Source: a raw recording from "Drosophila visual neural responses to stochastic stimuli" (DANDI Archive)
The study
The authors change ion channel expression in single cell types of the fly motion-detection circuit and ask how the timing of excitatory and inhibitory inputs to the direction-selective cells T4 and T5 relates to the speed tuning of motion detection.

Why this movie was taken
It is one of many recordings collected to compare visual responses of a given cell type in control and manipulated flies; it was not chosen for what it shows and may be uneventful. It shows the optic lobe of a living female Drosophila with the potassium channel slowpoke overexpressed in Mi1, a medulla neuron that excites T4. Mi1 neurons carry GCaMP6f (brighter when calcium rises), imaged by two-photon microscopy at 930 nm. One grey panel, fluorescence only. The session used visual stimuli, but what was shown in this clip, and when, is not stored. The clip is an excerpt (raw frames 4345-5124 of 11576), 4 raw frames averaged per frame, about 0.31 s apart at the stated 13 Hz, 0 to 59.69 s. Averaging hides faster changes. Frames appear already motion-corrected, so black margins or jumps may occur; stripes or uniform flicker are probably stray stimulus light. Light smoothing, fixed contrast, no bleaching correction. Scale and orientation unknown.

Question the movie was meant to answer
Does calcium in Mi1 neurons with slowpoke overexpression change during a visual stimulation session, and if so where and with what time course?

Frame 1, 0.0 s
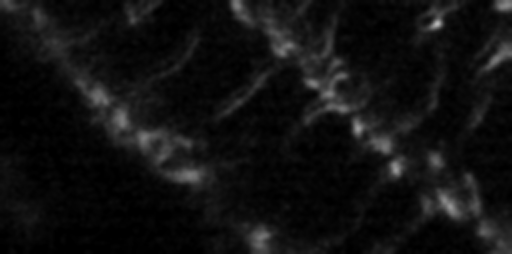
Mi1 neurons repeat once per visual column, each sending a thin neurite across the medulla and branching in a few layers. In this optical section GCaMP6f marks two roughly parallel bands of knotty arbors, joined only in part by fine oblique neurites, with more branches beyond the second band. Very faint rounded bodies lie outside the first band, across a dark gap, and are probably Mi1 cell bodies in the medulla cortex. If so, the first band is M1, the second M5, and the outer branches lead toward M9/10, where Mi1 meets T4 dendrites. Mi1 has been imaged in these three layers before (PMC6845231), but the orientation here is inferred.

In other work, light onset relieves Mi1 of glutamate inhibition from L1, with GABA receptors also contributing (PMC6845231); the cell depolarizes with graded potentials, calcium enters, and acetylcholine release excites T4. Slowpoke is a potassium channel opened by depolarization and calcium together, so extra copies should oppose depolarization and probably make responses briefer or smaller. GCaMP6f and the averaging blur quick kinetics.

At this moment the arbors are moderately bright and the connecting neurites dim. Much of that difference probably reflects membrane packing and how much of each cell lies in the focal plane, rather than activity. A single frame cannot separate resting calcium from a response, so this serves as a reference rather than a proven resting state.

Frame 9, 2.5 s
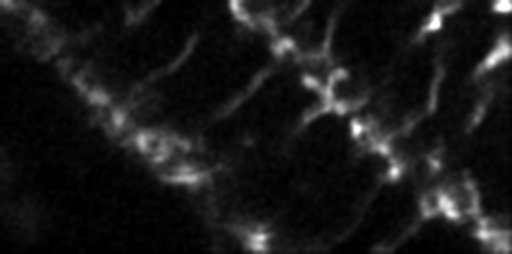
Mi1 calcium probably rises abruptly across much of the field at the end of this interval. GCaMP6f stays low and fluctuates slightly until about 1.8 s, then steps up within about 0.6 s. The outermost branches lead at 2.2 s; by 2.5 s they and the arbor just beyond the ring-shaped one reach more than twice their earlier level, and the ring about twice. The first band joins too, clearly in its lower clump and lowest arbor and only slightly along its upper stretch, so the size of the response differs along the band rather than simply between the two bands.

If this is a visual response, depolarization has probably opened voltage-gated calcium channels, and the added slowpoke has not abolished calcium entry. The unevenness could mean that some columns were driven more strongly, or that cells differ in calcium entry.

The second-band branches look crisper at 2.5 s, but the mid-band fork had already taken nearly this form by about 1.5 s, while the arbors were still dim. A focal shift therefore cannot explain most of the rise.

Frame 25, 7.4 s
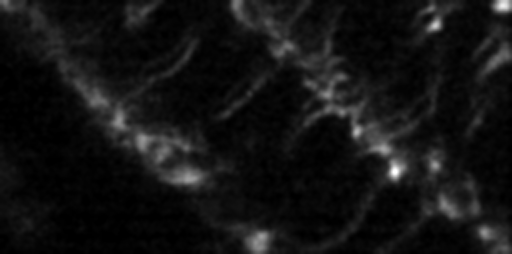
Mi1 arbors in both bands probably hold raised calcium for about 5 s and then lose it together. GCaMP6f dips between about 3.4 and 4.0 s, most in the outermost branches, but the ring-shaped arbor stays well above its level before the rise, so this is a shallow sag in one long response rather than a separate event. The signal climbs again by 4.9 s and peaks around 5.5 to 5.8 s in the ring, the knot beside it, the mid-band fork and the lowest first-band arbor. From 6.5 to 7.4 s the ring and the arbor beyond it lose more than half, and the lowest first-band arbor nearly half; the knot lets go more slowly.

GCaMP6f relaxes at roughly 1 to 5 per second in vitro (PMC5138832), so a plateau this long needs continuing calcium entry. If it is a visual response, added slowpoke has not cut it down to a brief transient. The decline would reflect closing calcium channels and calcium extrusion as the cells repolarize, and its speed is near the indicator's own limit.

Focus still shifts the mid-band branches between a crisp fork and thin strands, and probably exaggerates single steps, but it does not follow the long rise and fall.

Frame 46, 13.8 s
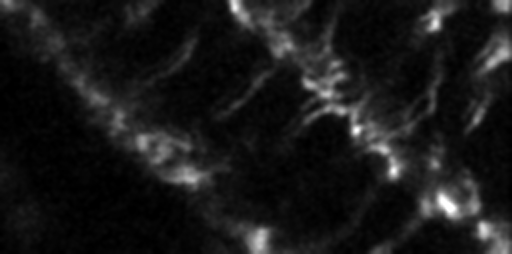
Mi1 arbors in both bands go through a quiet spell of about 5 s and then probably begin another calcium rise. After the sharp drop near 7.4 s the ring-shaped arbor stays low, while the knot beside it and the mid-band branches decline more gradually to a low near 10 to 11.5 s. The outermost branches recover first, around 12 s, the arbor beyond the ring jumps between 12.6 and 13.2 s, and the ring follows sharply by 13.8 s. The first band dips and recovers more weakly along its upper stretch, but its lowest arbor more than doubles from its low.

A fall lasting some 3 s in the slower arbors outlasts GCaMP6f's own decay, so calcium entry there probably waned gradually. Focus does not explain the quiet spell: the mid-band branches form a thick fork near 10.5 to 11.7 s, as they did while bright at 2.5 s, yet here they are dim. Mid-band strands look alike at 7.4 and 13.8 s while the ring is far brighter at 13.8 s.

This rise begins roughly 10 s after the previous one. Two rises cannot establish a rhythm, but the spacing would suit a repeating stimulus; spontaneous activity remains possible.

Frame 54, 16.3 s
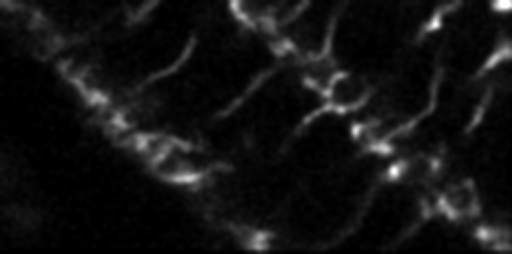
Mi1 calcium probably sags briefly and then rises across both bands before starting to fall. The ring-shaped arbor loses much of its 13.8 s peak by 14.5 s and regains only part of it, whereas the outermost branches, the upper stretch of the second band and the whole first band brighten from 14.8 s and are highest around 15.1 to 15.7 s. The upper first band about doubles from its low at 14.2 s. The ring is therefore a poor stand-in for the field here: different columns probably respond with different sizes and timing within one shared active period.

By 16.3 s GCaMP6f has dropped in nearly all arbors of both bands, although the neurites and the mid-band fork are then especially crisp. Sharper focus should have made thin branches brighter, so at least part of this shared loss is probably calcium leaving, as entry wanes and extrusion continues.

The strands resolve into a fork with a curved side branch during the same steps, so the exact size of the change is uncertain. A decline over about a second is compatible with GCaMP6f's own decay, so it does not show how fast slowpoke repolarizes the cell.

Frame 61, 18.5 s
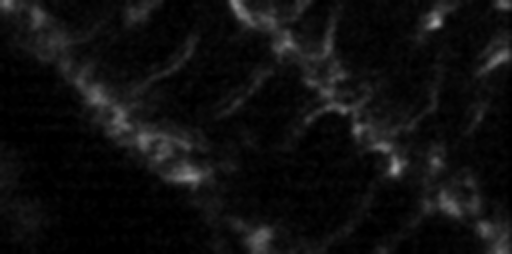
Mi1 calcium probably wanes across both bands as the second active period ends. After the first drop at 16.3 s the ring-shaped arbor brightens briefly at 16.9 s, with the mid-band branches and the first-band clump; this coincides with refocusing of the fork, so it is weak evidence of a response. GCaMP6f then fades from 17.2 to 18.5 s in the ring, the arbor beyond it, the mid-band branches, the outermost arbors and the lower first band, and least along the upper first band. At 18.5 s the whole field is near the level of the earlier quiet spell.

Movement of the tissue through focus blurs the fork and neighbouring oblique neurite at 16.6 s, but by 18.5 s the neurite is partly visible again while the ring has dimmed further, so defocus alone is an incomplete explanation.

The fall near 7 s also involved both bands, so the arbors seem to switch off together at the end of each bright spell. A shared loss of excitatory drive, for example renewed inhibition in dimmer light, could do that; added slowpoke's contribution cannot be separated.

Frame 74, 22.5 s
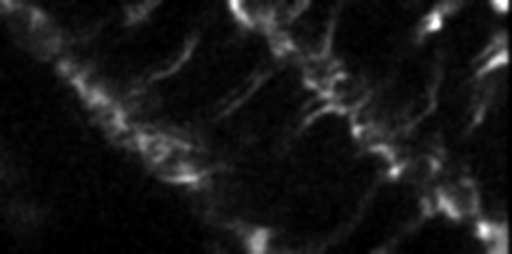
Mi1 arbors pass through a quiet spell, interrupted by one brief local rise, and then probably enter a third active period. GCaMP6f jumps in the ring-shaped arbor and mid-band branches near 19.1 to 19.4 s, mostly fades by 19.7 s and stays low at 20.3 s. The arbor just beyond the ring and the first band hardly join in, so a field-wide gain change is unlikely, although sharper focus may exaggerate the peak.

The second rise builds from about 21 s, first along the upper second band and the nearby upper first band. The arbor just beyond the ring brightens abruptly after 21.5 s, and by 22.5 s it and the outermost branches are strongest; the ring has gained about half and the first band rises more modestly. Different columns may therefore be driven in sequence, as a moving or patchy stimulus could do, but this is a guess. The mid-band fork at 22.5 s largely resembles that at 18.5 s, which favours calcium for the large gains.

The active periods have now begun near 2, 12 to 13 and 21 to 22 s, close to every 10 s. That spacing suggests a repeating drive, probably visual.

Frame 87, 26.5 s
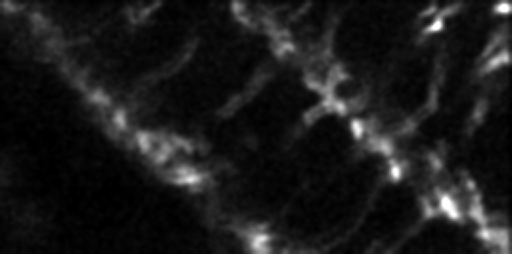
Mi1 arbors stay active through this interval, while the ring-shaped arbor fluctuates within the shared plateau. GCaMP6f in the arbor just beyond the ring and in the outer branches stays well above its quiet level, with the outer branches peaking around 25.2 s; the knot beside the ring and the first-band clump also remain raised. The ring peaks at 23.4 to 23.7 s, sags by 24.3 s, partly recovers by 25.5 s, slips at 25.8 s and then doubles by 26.5 s. The arbor beyond it also brightens in that last step, though proportionally less.

Calcium entry therefore probably continues for several seconds despite added slowpoke, with its strength changing locally. Neighbouring columns sampling different parts of a changing visual pattern could produce this, as could differences between cells.

Focus limits the reading of the last step: between 25.8 and 26.5 s the mid-band strands merge into a thick fork, and the inner oblique neurites broaden and blur. The earlier swings, from about 23 to 25.5 s, occur while the fork changes little, so at least those are probably calcium.

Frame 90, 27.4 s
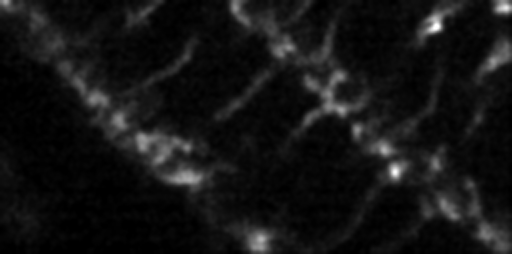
The third active period of the Mi1 arbors probably ends, as calcium entry wanes and calcium is extruded. GCaMP6f on the ring-shaped arbor's brighter side slips by 26.8 s, drops steeply by 27.1 s and is lower still at 27.4 s, while the arbor just beyond it also falls by about half. The outer branches and the lowest first-band arbor fade by roughly a third. The knot toward mid-band declines less, and the upper first band changes little, so the loss is largest in the columns that responded most.

Tissue movement blurs both bands at 27.1 s, making that step unreliable. By 27.4 s the oblique neurites are crisp again but the ring has not recovered, so blur alone does not explain its loss. A change of plane may still exaggerate it, because the mid-band fork has thinned and an outer branch has changed shape.

The active period lasted about 5 s, like the first. The final fall, within about a second, is compatible with GCaMP6f decay and therefore cannot reveal slowpoke's effect on repolarization.

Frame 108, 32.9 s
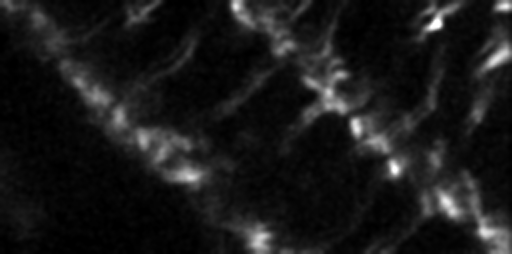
Mi1 calcium probably falls to a shared low and then rises across both bands in a fourth active period. GCaMP6f dims almost everywhere by 28.3 s and stays low for about 4 s, with the knot next to the ring-shaped arbor at its minimum near 30.5 s. The knot and the ring recover slightly through 32.0 s, then the outermost branches, the upper second band, the arbor beyond the ring and the first band all step up at 32.3 s, and most of the ring's gain follows by 32.9 s.

The step at 32.3 s comes while the mid-band branches are still not the thick fork of 32.9 s, so calcium rather than focus probably starts the rise. The later thickening of the fork and broadening of the inner oblique neurites may inflate the ring's gain.

As before, the first band joins, its lower part more strongly than its upper. The rise comes about 10 s after the last, which makes an external, repeating drive more likely than irregular spontaneous activity. If it is a visual response, arbors overexpressing slowpoke can still load calcium broadly; how much slowpoke limits it cannot be judged.

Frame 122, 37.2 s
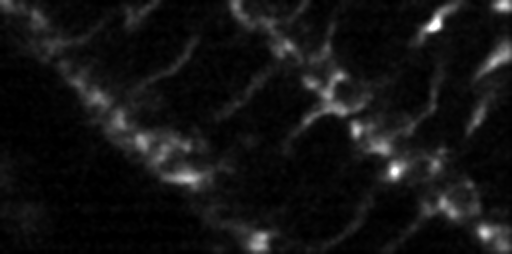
Mi1 arbors keep their calcium raised for about 5 s and then lose it together. GCaMP6f in the ring-shaped arbor climbs to a peak near 34.2 s, dips for a moment at 34.8 s and is back by 35.1 to 35.7 s. The dip is shared by nearly every arbor and lasts a single frame or two, so tissue movement probably causes much of it. The ring then settles at a lower level through 36.9 s, while the knot beside it, the arbor beyond it and the lower first band stay strong. By 37.2 s all of these have dropped, the ring and the arbor beyond it by about a third, and they are still falling.

A plateau this long again requires continued calcium entry, so added slowpoke does not restrict these cells to brief transients. The shared end at 37.2 s is what a drive switching off in many columns at once would produce.

The mid-band fork is thick through most of the plateau and thins during the ring's later decline, so depth may exaggerate that decline. It does not set the ring's level: the branches were thin strands when the ring was bright at 13.8 s and a thick fork when it was dim near 11 s.

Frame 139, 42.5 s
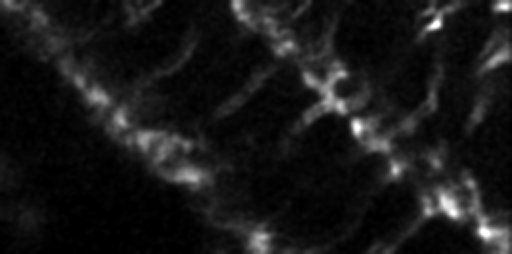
Mi1 arbors pass through a quiet spell of about 4 s, and then calcium probably rises sharply across both bands in a fifth active period. GCaMP6f falls by 37.5 to 38.2 s and stays low through 41.5 s; the ring-shaped arbor makes only small transient gains near 40.3 and 41.2 s, close to the fluctuation between frames. The rise starts at 41.8 s, and by 42.5 s the ring's signal has more than doubled, the arbor beyond it has nearly tripled, and the outermost branches and an arbor nearer mid-band have also brightened strongly. The lowest first-band arbor nearly doubles and the clump gains about 40 percent, while the knot next to the ring recovers only partly.

A renewed excitatory drive to many columns could explain this, with calcium entry persisting despite added slowpoke. It arrives about 10 s after the previous rise, which strengthens the case for a repeating stimulus.

The mid-band fork thickens by 42.5 s, but the ring had already doubled at 42.2 s, before the fork reached that form. Depth may therefore add to the last step without explaining the onset.

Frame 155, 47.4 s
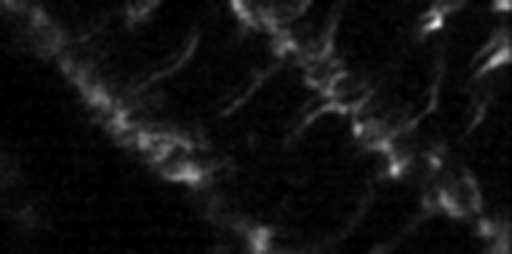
Mi1 calcium probably stays raised for about 5 s, strongest at first in the ring-shaped arbor, and then falls together in both bands. GCaMP6f in the ring is highest from 42.5 to 44.0 s and then continues at a lower, fluctuating level, with a low at 45.8 s and partial recovery by 47.1 s. The arbor beyond it follows a similar course. The outermost branches and the upper part of both bands instead are brightest later, around 45.5 to 47.1 s, so activity shifts along the bands rather than simply ending. By 47.4 s the ring and the arbor beyond it have lost about half in a single step, and the other arbors dim with them.

The plateau needs calcium entry to continue, because GCaMP6f alone decays faster; if so, added slowpoke does not limit Mi1 to brief transients. The changing distribution could reflect a stimulus that varies over the visual field, but that is a guess.

The mid-band fork thins by 46 to 47 s and depth probably exaggerates some of the ring's decline. Similar strands are seen just before and just after the final drop, so focus does not readily explain it.

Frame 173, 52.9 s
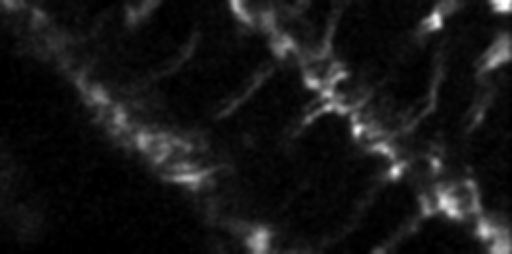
Mi1 calcium probably stays low for about 4.5 s and then rises over about a second in a sixth active period. GCaMP6f in the ring-shaped arbor makes only brief small gains, near 48.9 and 49.8 s, and otherwise changes little through 51.7 s. By 52.0 s both sides of the ring and the arbor beyond it have brightened, and by 52.9 s the entering neurite, the knots toward mid-band and the outermost branches have joined in. The lower clump and lowest arbor of the first band also rise.

Focus does not explain this rise. The mid-band fork is already thick from about 50 to 51 s while the ring remains modest, and its strands are finer at 52.9 s as the ring peaks. The outer neurite also looks similarly crisp at 47.4 and 52.0 s, yet the ring is much brighter.

The first band's upper stretch fades slightly meanwhile, excluding a uniform gain change, though tissue tilt could contribute. The onset comes about 10 s after the last, so slowpoke-overexpressing Mi1 probably admits calcium each time a regularly repeating drive returns.

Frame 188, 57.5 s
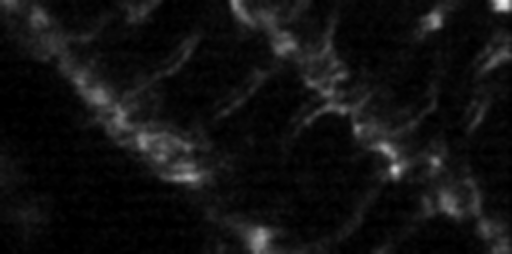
The sixth active period of the Mi1 arbors continues in two parts and then ends. After 52.9 s the ring-shaped arbor drops back nearly to its quiet level by 53.5 s and stays there to 54.2 s, while the outermost branches remain raised, so drive probably weakens locally rather than stopping. From 54.5 s the ring regains calcium, with peaks near 55.1 and 56.0 to 56.3 s, and the mid-band fork, the knot and the lower first band rise with it. By 57.2 s the ring and most arbors of both bands fall sharply, and they are low by 57.5 s; the farthest outer branch lets go later.

The rise from 54.5 to 56.0 s is the better evidence for calcium entry, since the mid-band fork and outer neurite look similar at both times. The first dip is weaker, because an inner connecting neurite and the first band's upper stretch brighten as the ring fades, suggesting tilt. The fork is about the same thin, curved-branch form before and after the final drop, so depth is unlikely to cause it.

Activity again spans about 5 s, in step with the earlier periods. Stimulus records would be needed to tie it to a visual event, and a comparison of matched stimuli to judge slowpoke's effect on its timing.

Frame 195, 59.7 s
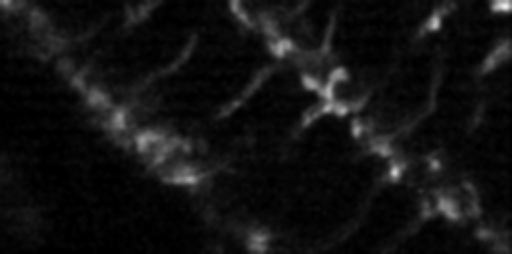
Most Mi1 arbors stay quiet as the clip ends, with only local changes in the mid-band fork. GCaMP6f in the fork jumps at 57.8 s, but fine strands merge into thick branches in that same step, so a focal shift could produce it. The fork then keeps much the same outline while fading to a low near 59.1 s, which makes a small, brief loss of calcium plausible. It brightens again at 59.7 s, along with a slight gain in the first-band clump, while the ring-shaped arbor and the arbor beyond it stay low.

That last step rests on one frame, the inner oblique neurite thickens with it, and it comes about 2 s before the next active period would be due if the roughly 10 s spacing held. It is therefore not safe evidence of a new rise.

Overall, slowpoke-overexpressing Mi1 probably loads calcium six times, for about 5 s each, with about 5 s of quiet between. Such regularity points to a repeating stimulus, but showing that, or any change in response timing, needs the stimulus times and matched controls.

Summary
Mi1 neurons, one per visual column, carry light-increment signals across the medulla and excite T4. Depolarization opens calcium channels; slowpoke, a potassium channel opened by voltage and calcium, should oppose it. GCaMP6f marks two arbor bands, probably M1 and M5 because faint cell bodies lie outside the first, with branches toward M9/10 beyond.

Mi1 calcium probably rose six times on a regular cycle of about 10 s: roughly 2–7, 13–17, 22–27, 32–37, 42–47 and 52–57 s, with about 5 s of quiet between. Most parts of both bands joined each time, with local fluctuations within each plateau. High-to-low ratios ranged from about 1.3 at one end of both bands to 1.8 toward the other, and 2.6 in the arbor beyond the ring.

Tissue moved repeatedly through focus and distorted single steps, but the shape of the mid-band fork did not follow the 10 s cycle. Dark background and cell bodies hardly changed, so stray light or gain is unlikely.

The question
Largely answered for calcium. It does change, in both bands and the outer branches, with rises and falls mostly within about a second around plateaus near 5 s, and no sustained trend. A 10 s sinusoid explains about 74 percent of the variance of the bright arbors' mean signal, and high phases exceed low ones at matched fork shape. This regularity points to a repeating stimulus; Mi1 is known to follow 5 s light flashes with a transient and then a plateau (PMC6845231). Stimulus identity and timing are not stored, so a visual cause is probable, not shown. One control fly also shows a cycle near 10 s, while the other control and two further slowpoke flies cycle more weakly or unclearly, so these clips do not show whether slowpoke altered size or speed.

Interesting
1. Modulation grows along both bands in parallel, and the lowest first-band arbor (ratio 1.8) matches the ring. Columns at one end may be better driven, for example because their receptive fields fall on the screen. Confidence is moderate for the gradient, low for the cause, since focus or expression could differ. Receptive-field mapping would test it.

2. Neighbouring arbors differ within a shared active period: outer branches stay raised near 54 s while the ring is dim. They may belong to columns seeing different parts of a changing pattern. Confidence is moderate that they differ, low on why. Sparse labelling and known stimuli would decide.

3. Calcium stays high for about 5 s despite added slowpoke, far beyond GCaMP6f decay, so entry probably continues, perhaps from sustained drive. Confidence is moderate. Voltage imaging during long light steps, in control and overexpressing flies, would test whether slowpoke shortens depolarization.

